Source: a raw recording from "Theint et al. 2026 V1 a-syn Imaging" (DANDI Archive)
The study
Lewy body dementias involve alpha-synuclein aggregates in cortical neurons and impaired visual perception. Thy1-jRGECO1a mice received alpha-synuclein pre-formed fibrils, which seed aggregates, or a control solution in primary visual cortex (V1), and were imaged awake through a cranial window over the following months.

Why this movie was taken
It is one of many recordings of spontaneous or visually evoked activity. Mouse 271, head-fixed, 4 months after injection; the file does not say which injection. Two-photon imaging of upper-layer V1. Left: fluorescence of jRGECO1a, a red calcium indicator that brightens when neurons and their processes fire; it does not report aggregates. Right: same field, dF/F against each pixel's 30th percentile, black 0% to white +76%; fine flicker is photon noise. By protocol, gratings drifting in one of 8 directions were shown to the opposite eye for 1 s, with 3 s of gray between; onsets and directions are not in the file. 59.6 s excerpt, 150 frames, each averaging 4 raw frames taken at 10 Hz (0.4 s per frame); 1.1 µm pixels. Sideways motion aligned; motion in depth and bleaching uncorrected. Nobody chose it for its content.

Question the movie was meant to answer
How do V1 neurons behave during grating presentation, and does alpha-synuclein pathology affect that activity?

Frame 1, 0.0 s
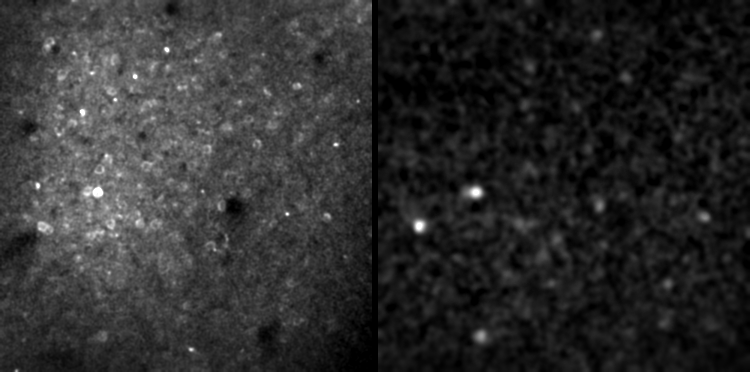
The tissue is upper-layer visual cortex, where excitatory neurons receive input relayed from the retina through the thalamus as well as from neighbouring cortical cells, with local inhibition keeping their firing sparse. In mouse V1 many of these neurons prefer particular directions of motion, so each grating should recruit a different small subset. Spikes open voltage-gated calcium channels, and jRGECO1a reports the calcium that enters; the signal outlasts the spikes by a fraction of a second or more. Many cell bodies appear as rings because the indicator is largely kept out of the nucleus, while the haze between them is neuropil, the mesh of dendrites and axons. Dark round gaps are probably blood vessels. The experiment asks whether seeded alpha-synuclein alters this activity, but this mouse's injection is unknown and aggregates are not labelled.

At this moment few cell bodies are active. Two neurons have strongly raised calcium, one of them bright throughout its soma, and a few others, including one touching a large vessel near the centre, are weakly elevated. Most ringed cells stay near baseline, while the neuropil is about 6% above its own, so some shared input is probably present without a population-wide burst of firing. Several small, intensely bright spots show no matching dF/F rise, so they are probably stable indicator accumulations, perhaps lysosomal as in other jRGECO1a mice (PMC4846379, PMC6181368), rather than firing cells. Whether a grating is on cannot be told.

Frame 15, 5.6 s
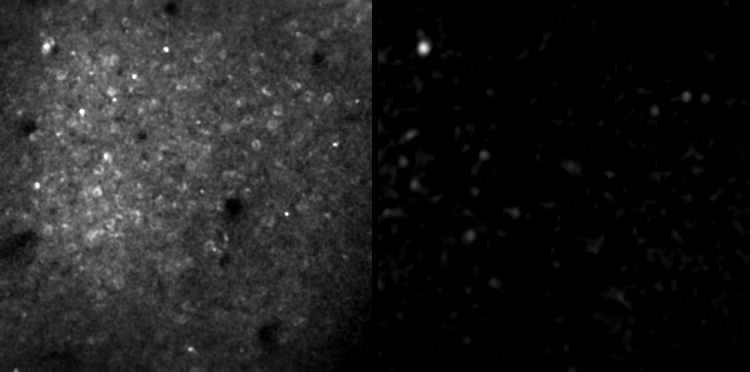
Activity passes between small, changing groups of neurons while neuropil calcium rises and falls beneath them. Of the two neurons active at the start, one drops sharply by 0.8 s; the other, beside the large left-hand vessel, fades more slowly, while a different central neuron fires strongly along with several cells near that vessel. The neuropil stays high from 0.4 to 1.2 s, then sinks at 2.0 and 2.4 s with hardly a cell raised. It lifts again by 2.8 s, before cell bodies follow: two upper-right neurons at 3.2 s and, at 4.4 s, the neuron beside the small upper-left vessel and the one touching the central vessel. By 4.8 s both starting neurons are strongly active together again. Now they have subsided and the neuropil is at its lowest so far, yet the upper-left neuron, bright in most frames since 4.4 s, is still active.

Rapid falls fit brief spike bursts followed by calcium extrusion. The neuropil peaks and the joint return of the starting pair are roughly 4 s apart, as the grating cycle would be, but two repeats could be spontaneous. Slight movement in depth could contribute to the neuropil's fall.

One correction: the compact bright spot at the far left does fluctuate, so it may be an active cell, whereas most others stay constant.

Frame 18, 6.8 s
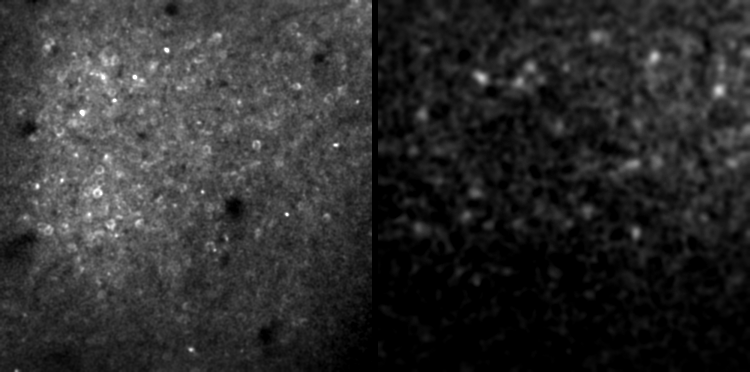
Two neurons fire in turn, and then a diffuse rise spreads across much of the neuropil. The neuron beside the small upper-left vessel drops near baseline by 6.0 s, just as another in the lower left flares; that one is largely dark again by 6.4 s, as expected of a brief spike burst. At 6.8 s the haze brightens within one frame, strongest in the upper half and weak at the bottom, with only a few compact bright points.

Shared input from a grating, or an arousal or movement signal, could drive dendrites and axons together this way. But the tissue has probably also moved in depth: from 6.4 s some ringed cells fade, others appear, and a dark vessel-like line and a thin process come into view. A tilted shift could produce the uneven rise, so this is not clear evidence of a population response.

The far-left spot dims slightly during this shift, so movement affects it too, but that does not explain its earlier rises, and it may still be an active cell.

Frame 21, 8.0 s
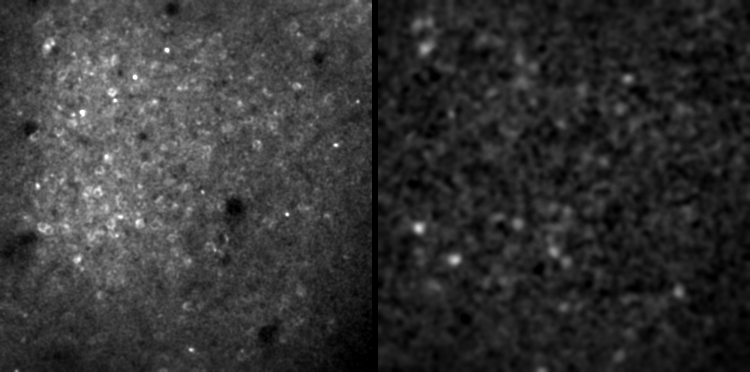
The tissue settles back toward its earlier depth, and sparse firing resumes in a new set of cells. Ringed cells and the thin process that appeared during the shift are still visible at 7.2 s, but by 7.6 s they have faded or vanished while other cells on the left return, so fluorescence changes up to then mix calcium with movement. The neuropil rise collapses by 7.2 s with the plane still displaced, so a brief shared input may have contributed to it.

One upper neuron flares at 7.6 s and is nearly dark 0.4 s later. By 8.0 s two lower-left neurons are strongly active, one of them the cell beside the large left-hand vessel that was already rising at 7.6 s, and the neuron beside the small upper-left vessel is active again, suggesting repeated bursts. Neuropil calcium also rises to about 10%, higher than at 6.8 s and now across the whole field including the bottom. With the plane steadier, this even rise fits shared synaptic drive better than the 6.8 s one did. It comes about 4 s after the previous even peak, at 4.0 to 4.4 s, as a grating response would, though arousal and residual depth movement remain possible.

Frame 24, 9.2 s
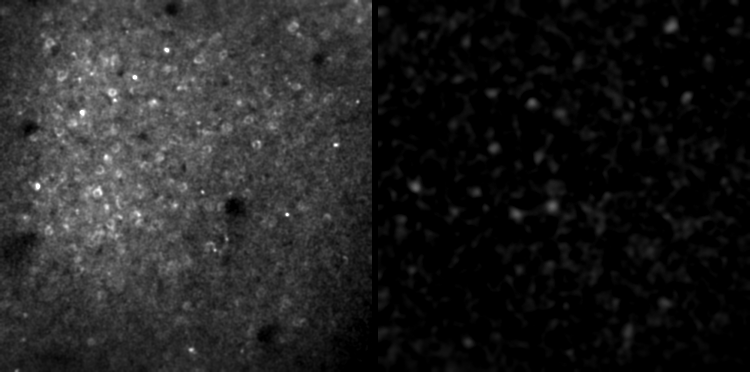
Firing passes to other neurons, and then the network becomes quieter as the tissue probably shifts in depth again. The neuron beside the small upper-left vessel stays active at 8.4 s but has subsided by 8.8 s, when a pair of upper central neurons and one beside the lower-right vessel are raised. One of that pair is already rising at 8.4 s and lingers weakly at 9.2 s, while its neighbour flashes for a single frame. This staggered timing fits individually driven bursts better than one synchronous volley.

The two lower-left neurons dim at 8.4 s, return at 8.8 s and disappear at 9.2 s. Their resting outlines also weaken as other ringed cells appear, so this blinking may be partly movement rather than repeated firing. By 9.2 s the neuropil is low across the field, suggesting shared drive has ebbed, as in a gray period or an arousal change, though displacement may contribute. The far-left spot brightens from 8.8 s without settling whether it is an active cell.

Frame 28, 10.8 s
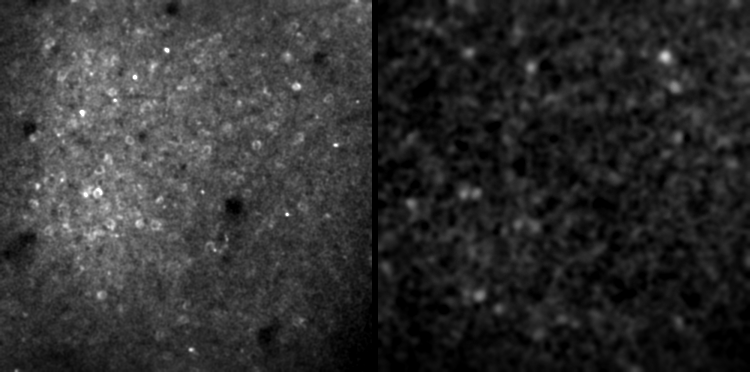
The network falls nearly silent and then receives what is probably shared input, though its abrupt onset is mixed with movement. Neuropil calcium sinks through 9.6 s to almost nothing at 10.0 s, with hardly a neuron raised, then rises to about 5% within 0.4 s and 8% at 10.8 s. The 10.4 s onset is weighted to the upper half, like the 6.8 s one, and the far-left spot dims sharply, so the tissue has probably shifted into a similar plane. By 10.8 s the rise is much more even across the field, which a tilted shift explains less well than calcium in dendrites and axons does.

A neuron beside the upper-right vessel joins at 10.4 s and strengthens at 10.8 s, when its neighbour, until then a resting ring, fills brightly. Lower-left cells also brighten, but the dark line and thin process have returned, so their gain may be partly displacement.

The rise starts only 2.4 s after the strong 8.0 s peak, so it does not continue the roughly 4 s spacing of the even rises so far. Arousal or movement could produce both it and the shift.

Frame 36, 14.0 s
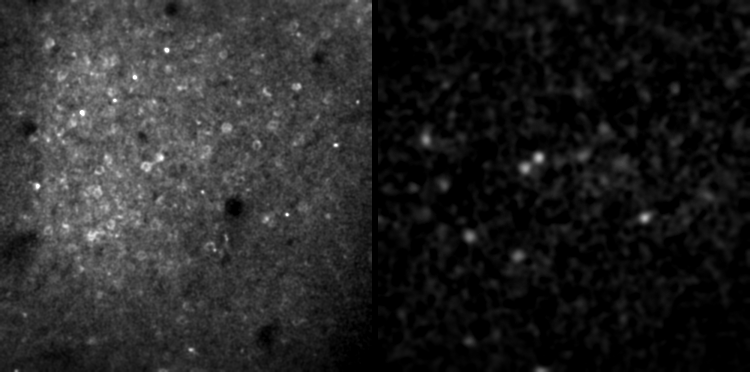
Shared drive eases, peaks again and ebbs, while individual neurons fire on their own schedules. At 11.2 s the neuropil has dimmed somewhat, and two neurons are strongly active: the upper neuron that flared at 7.6 s and the second of the upper-right pair, whose partner has already gone dark. At 11.6 s two other neurons, one central and one lower left, are briefly the brightest. By 12.0 s neuropil calcium is about 9% up across the field and another lower-left neuron has begun firing. That neuron stays bright at 12.4 and 12.8 s, after the haze has fallen, so it probably fires repeatedly rather than in one short burst. Most cells that were active with it at 12.0 s fade within a frame.

By 13.6 s it is dark and a central neuron is active. Its immediate neighbour joins at 14.0 s as the neuropil falls low, consistent with common local input or chance. Changed ring outlines suggest some depth movement.

The 12.0 s peak follows those at about 0.4, 4.0 to 4.4 and 8.0 s at the grating interval. The earlier 10.4 s onset does not, so more than one kind of shared input probably acts here.

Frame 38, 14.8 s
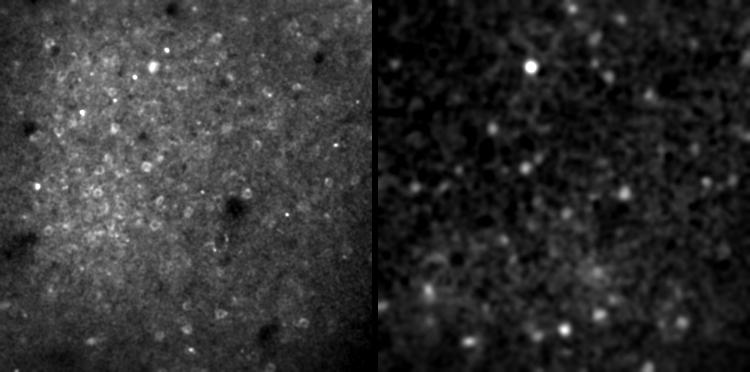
One upper neuron fires strongly while the tissue probably shifts in depth again, so much of the apparent recruitment around it is doubtful. Of the central pair, one cell has largely faded by 14.4 s, but its neighbour stays moderately raised through 14.8 s. Their separate decay suggests that they fire independently, even if a common input started both. Few other cells are active at 14.4 s.

At 14.8 s the upper neuron, the same one that flared at 7.6 and 11.2 s, goes from faint to filled brightly throughout its soma within one frame. That far exceeds the resting rings, so a strong spike burst is the likeliest cause. Many weaker cells also appear, especially toward the bottom. Several are new ringed outlines, and a new dark gap opens at the upper left, so many have probably entered the plane rather than begun firing.

The neuropil rises from about 4% to 8%, as high as at 10.8 s but more in the lower half, unlike the earlier upper-weighted rises. A tilt in another direction could explain this, though some shared input remains possible.

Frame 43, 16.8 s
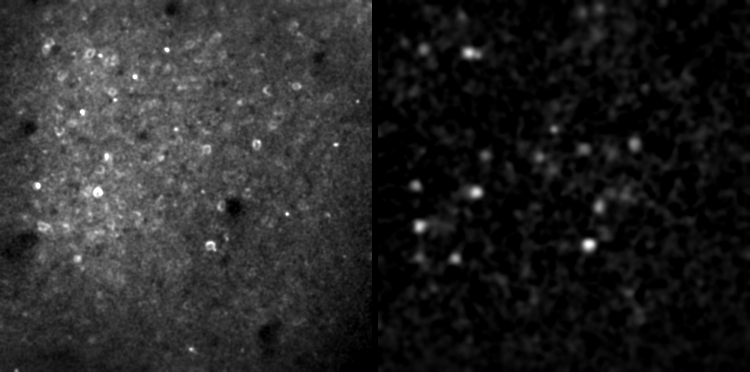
Firing passes through a series of neurons and coincides with the strongest shared rise so far. The upper neuron stays very bright at 15.2 s, then fades until it is near baseline by 16.4 s, as expected when a strong or prolonged burst is followed by calcium clearance. A neuron left of the central vessel peaks at 15.2 s and a lower-left one at 15.6 s.

At 16.0 s neuropil calcium rises to about 10% across the field, bottom included, while another upper neuron flares and is nearly dark by 16.4 s. Cell bodies then follow as the neuropil falls: the cell touching the central vessel, one above and right of it and one beside the large left-hand vessel at 16.4 s, and both neurons that opened the movie at 16.8 s, with a new cell below the central vessel. The first and third of these were also active together at 4.4 s, and the opening pair at 4.8 s, so an earlier group has probably been recruited again. Their somata fill, which fits spiking better than displacement does, though new ring outlines suggest some depth movement.

Even peaks near 0.4, 4.0 to 4.4, 8.0, 12.0 and 16.0 s are now spaced at the grating interval, followed twice by the same neurons. Visual drive is becoming the likelier cause, although the 10.4 s rise stands outside the series.

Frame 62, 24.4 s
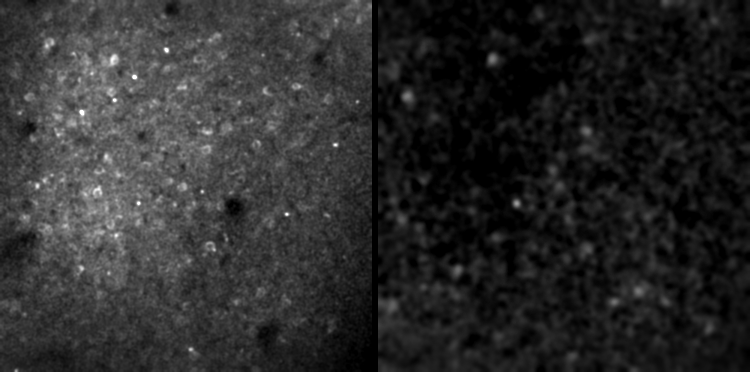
Firing continues in scattered strong bursts, with shared rises at 20.4, 22.0 and 24.4 s and near silence between the last two. One lower-left neuron is bright at 17.6 and 18.0 s, dips, and is brighter still at 18.8 and 19.2 s, fitting repeated spiking; a second neuron nearer the bottom is also strongly active at 19.2 s. An upper central neuron is raised at 18.0 and 19.2 s.

Neuropil calcium then climbs to about 8% at 20.4 s, evenly across the field, and a neuron left of the central vessel fires as it peaks and outlasts its fall at 20.8 s. This is 4 s after the 16.0 s peak, where a grating response would be expected. A second rise at 22.0 s, with several upper-right cells active, falls between the expected times and so probably has another source, such as arousal or spontaneous input.

By 23.2 to 23.6 s the neuropil has dropped almost as low as at 10.0 s. Shared input has probably ebbed, though uniform dimming by movement could contribute. The rise at 24.4 s is back on the 4 s spacing, but it spares the upper left, and a compact bright spot appears left of the central vessel, so a tilted shift probably contributes.

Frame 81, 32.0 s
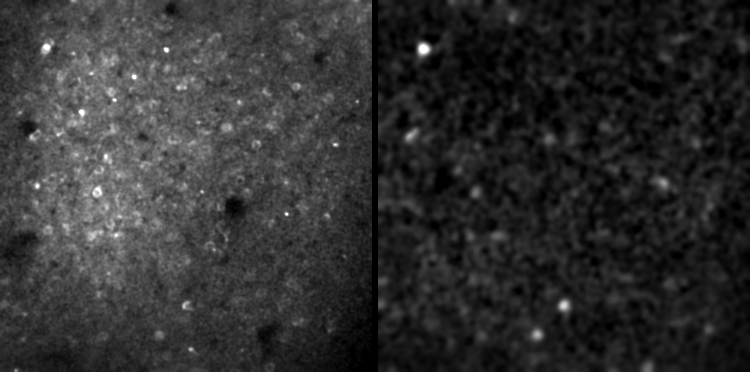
The network alternates between near silence and shared rises, each followed by a different mixture of strongly firing neurons. Just after the 24.4 s rise, two lower neurons flare together at 24.8 s. Neuropil calcium is low at 25.6 and 26.8 s, with only scattered cells raised. From 27.2 to 28.0 s it rises across the field to about 9%: the recurring upper neuron fires first, then an upper-left neuron intensely, and others, including a lower-left pair, join. At 28.8 s, with the haze already low, the neuron beside the large left-hand vessel is brightest. A weaker, lower-weighted rise at 30.0 s, beside newly changed outlines, could be partly displacement, and by 30.8 s almost all cells are quiet.

At 32.0 s the neuropil jumps again to about 8%. The neuron beside the small upper-left vessel, near the corner, is now very bright; this is the cell active at 4.4 to 5.6, 8.0 and 12.0 s, and also at 25.6 and 27.6 to 28.8 s. Two lower neurons are active, while the 28.0 s pair is near baseline.

Both strong rises continue the 4 s series through 16.0, 20.4 and 24.4 s, which favours visual drive. Gratings of different directions could recruit different subsets, but the corner neuron's repeated firing suggests broader tuning or an added state signal.

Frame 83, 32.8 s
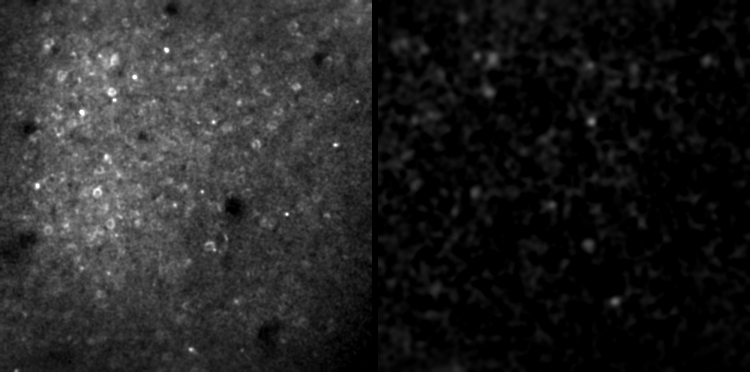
The burst of activity at 32.0 s ends quickly, and the network drops back to near silence. Within 0.4 s the neuron near the upper-left corner falls from very bright to weakly raised and the two lower neurons come close to baseline, consistent with spiking having stopped and calcium being cleared. Most ringed cells still keep their outlines at 32.4 s, so depth movement is unlikely to explain all of this fall. A neuron beside the upper-right vessel brightens as the others fade, then dims by 32.8 s, while one left of centre stays weakly raised throughout.

Neuropil calcium ebbs in two steps, reaching low levels by 32.8 s, especially in the lower half. Shared input has probably subsided, as after a grating or a brief arousal change. By then new rings at the upper left and compact bright spots near the centre have appeared, so the tissue may have shifted in depth, making the last drop and the weak upper-left signals less certain. But one of these central spots also appeared at 0.4, 20.4 and 24.8 s, at nearly the same point after the 4 s marks, so it may instead be a small neuronal process that responds with the cycle.

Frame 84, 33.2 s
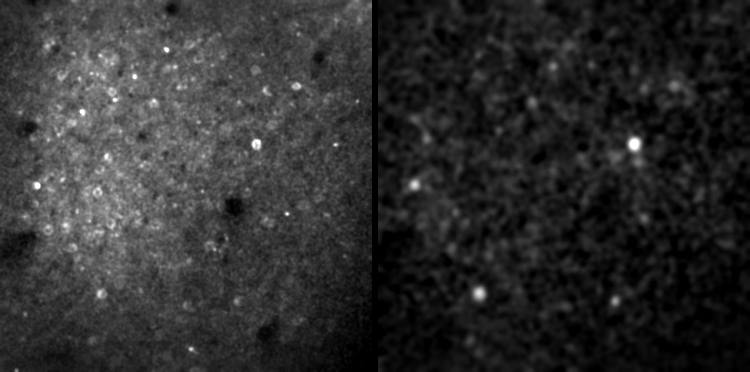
Two widely separated neurons fire strongly out of the lull, while neuropil calcium rises with them. A neuron above and to the right of the central vessel goes from a resting ring to a brightly filled soma within 0.4 s, and a lower-left neuron brightens from a faint outline. Both cells were already visible in the previous frame, so calcium entry during spike bursts explains their gains better than movement alone does. Their shared onset could reflect common input or chance.

The neuropil climbs from about 2% to 7% in one frame, nearly as high as at 32.0 s, so shared drive has probably returned briefly although few somata fire strongly. The compact spots near the centre have vanished and the prominent upper-left rings have faded, so the tissue may be moving back from a displaced depth, which could account for part of the rise. The far-left spot also brightens. This second rise comes only 1.2 s after the 32.0 s peak; the neuron above and right of the central vessel also fired at a similar delay after the 4.0, 16.0 and 24.0 s marks, so a delayed visual response is plausible for that cell, but a grating is not proven.

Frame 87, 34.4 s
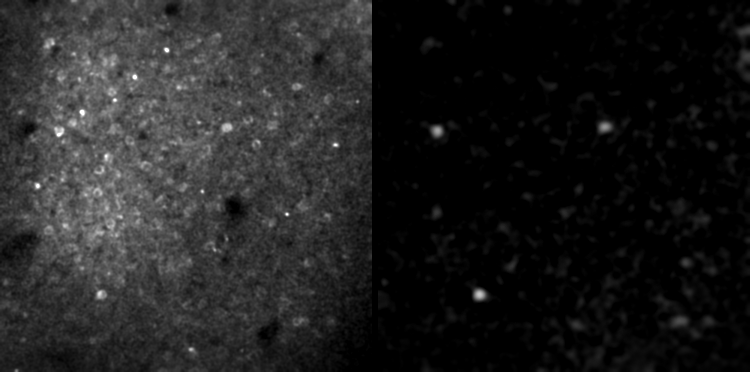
The two neurons that began firing together now part ways, while neuropil calcium ebbs to near silence. The neuron above and to the right of the central vessel returns to a resting ring by 33.6 s, as after one brief burst, with its outline still in the plane. The lower-left neuron stays active throughout, dipping at 33.6 s, peaking at 34.0 s and still raised at 34.4 s, so it probably fires repeated bursts, as it did from 17.6 to 19.6 s. Their different durations suggest separate drive, even if a common input started both. Another lower-left cell to its right flashes only at 33.6 s, when the far-left spot is also bright.

By 34.4 s a neuron just right of the small left-hand vessel and another above the central vessel are filled brightly against almost dark neuropil, so their firing does not need broad shared input. New rings appear on the right, suggesting another depth shift, which may contribute to the neuropil's fall. No grating response can be identified at this point of the 4 s cycle.

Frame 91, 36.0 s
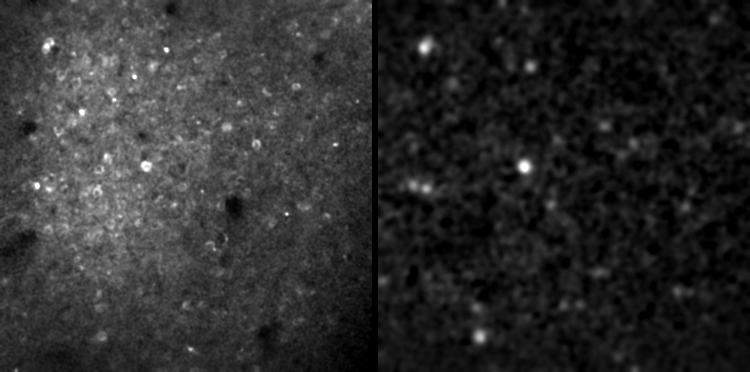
The network falls almost silent and then receives another episode of shared input. By 34.8 s the three active neurons have faded together and the neuropil is nearly dark. Their resting outlines are still faintly visible, so calcium clearance explains much of the fall. At 35.2 s one lower-left neuron, the cell that flashed at 33.6 s, fires alone; it has dimmed by 35.6 s, when scattered others start to rise.

By 36.0 s neuropil calcium has lifted across the field to about 6%. The neuron near the upper-left corner and one above and left of the central vessel build over two frames to very bright. Both were already resting rings, so repeated spiking is likely.

This rise extends an even series at about 4 s intervals that has been present since the start, most recently at 20.4, 24.4, 28.0 and 32.0 s, so visual drive is now the best explanation for it. The corner neuron also fired near the 4, 8, 12, 28 and 32 s peaks, which could mean broad tuning, similar gratings or arousal tied to each grating. The far-left spot brightens with an adjacent cell, but a normally stable spot on the right dims, so depth movement may contribute.

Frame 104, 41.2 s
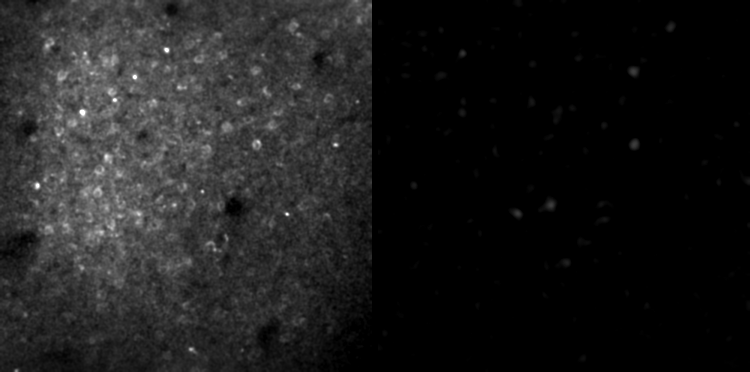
Activity passes through several sets of neurons, followed by a modest neuropil rise and near silence. By 36.8 s the haze has ebbed, and the neuron above and right of the central vessel fires strongly with one beside the large left-hand vessel; both belong to the group that fired at 16.4 s, again just after a neuropil peak. At 37.6 s active cells cluster on the left while the right half is dark, so a tilted depth shift may contribute. At 38.4 s the neuron just right of the small left-hand vessel, first seen strongly active at 34.4 s, is intense, as is a cell near the bottom already rising at 37.6 s.

At 39.6 s the upper-left corner neuron and a lower-left cell, both active at 36.0 s, fire together again, suggesting shared drive. Neuropil calcium lifts evenly to about 5% at 40.0 and 40.4 s with little strong somatic firing, on the 4 s series. As it falls at 40.8 s, an upper-right neuron flares, and the neurons beside the left-hand vessel and touching the central vessel join it. This order, neuropil first and then a recurring group of cell bodies, fits a visual response relayed through shared input.

By 41.2 s the neuropil is nearly dark. Several weak signals match sharpened or new rings, so displacement probably deepens this fall beyond calcium clearance.

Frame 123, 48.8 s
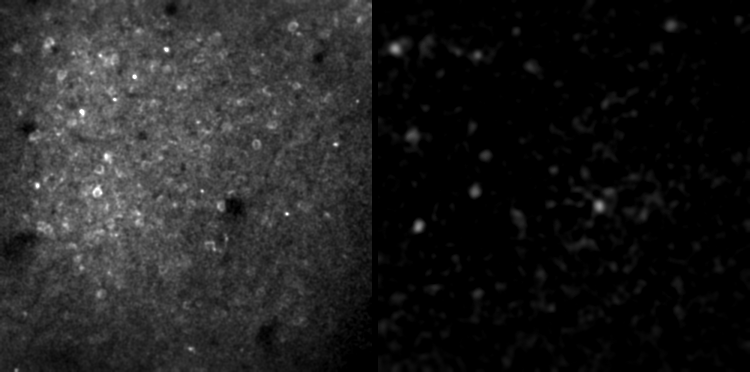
The network passes through two modest shared rises, each followed by selected neurons, with near silence between them. At 42.4 s a few left and central neurons fire against low neuropil. Neuropil calcium lifts to about 5% at 43.2 s with little strong somatic firing, perhaps reflecting mostly subthreshold drive or axonal input, and stays slightly raised. At 44.8 s two neurons above and right of the central vessel, one upper-left and one lower-left neuron turn bright, with weaker neighbours. The right-hand pair were already clear rings at 41.2 s with only weak signals, so spiking explains their gain better than displacement, and both had fired shortly after earlier neuropil peaks.

By 45.6 s the neuropil has fallen to the lowest level yet, and it returns in small, uneven steps at 47.2 and 48.0 s, where a tilted shift may contribute. An upper neuron fires strongly at 48.0 s and another at the far upper left at 48.4 s. Both episodes fit the 4 s series, though more weakly than earlier ones.

By 48.8 s neuropil is low again. The cell touching the central vessel and the one beside the large left-hand vessel are active together, as they were after the peaks at 4, 16, 36 and 40 s. Their repeated timing makes calcium a better reading than movement into the plane.

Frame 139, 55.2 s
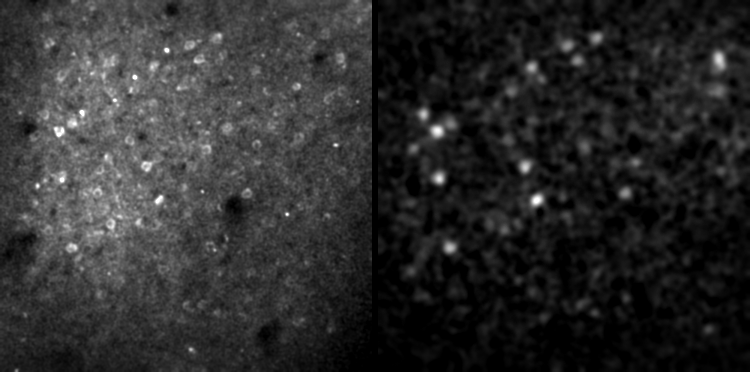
The network passes through three shared rises separated by low activity. At 50.0 s one upper neuron fires against dark neuropil. By 50.8 s the haze has risen, mainly in the upper half, with neurons raised at the top and left. The far-left spot is strongly dimmed at this time, so displacement probably shapes that rise, which also falls off the 4 s series.

By 51.6 and 52.0 s the neuropil is nearly silent, but at 52.4 s it rises evenly to about 6% while a neuron left of the central vessel fires strongly, and both fade in the next frames. This rise is only 0.4 s later than the 4 s series predicts, and the same neuron fired with the 20.4 s rise, so visual drive fits well. The lower-left neuron that burst at 18 and 34 s then fires strongly at 53.2 s and is still raised at 54.0 s, when an upper neuron flares.

At 55.2 s neuropil calcium is raised again, weakest at the bottom, and many more somata are active. A cluster beside the small left-hand vessel, a lower-left cell and part of the upper group were also raised at 50.8 s, so similar input may have returned. But similar rings reappear and the far-left spot dims again, so a recurring depth shift may contribute. Two filled neurons left of the central vessel, dark at 50.8 s, more likely reflect new spiking.

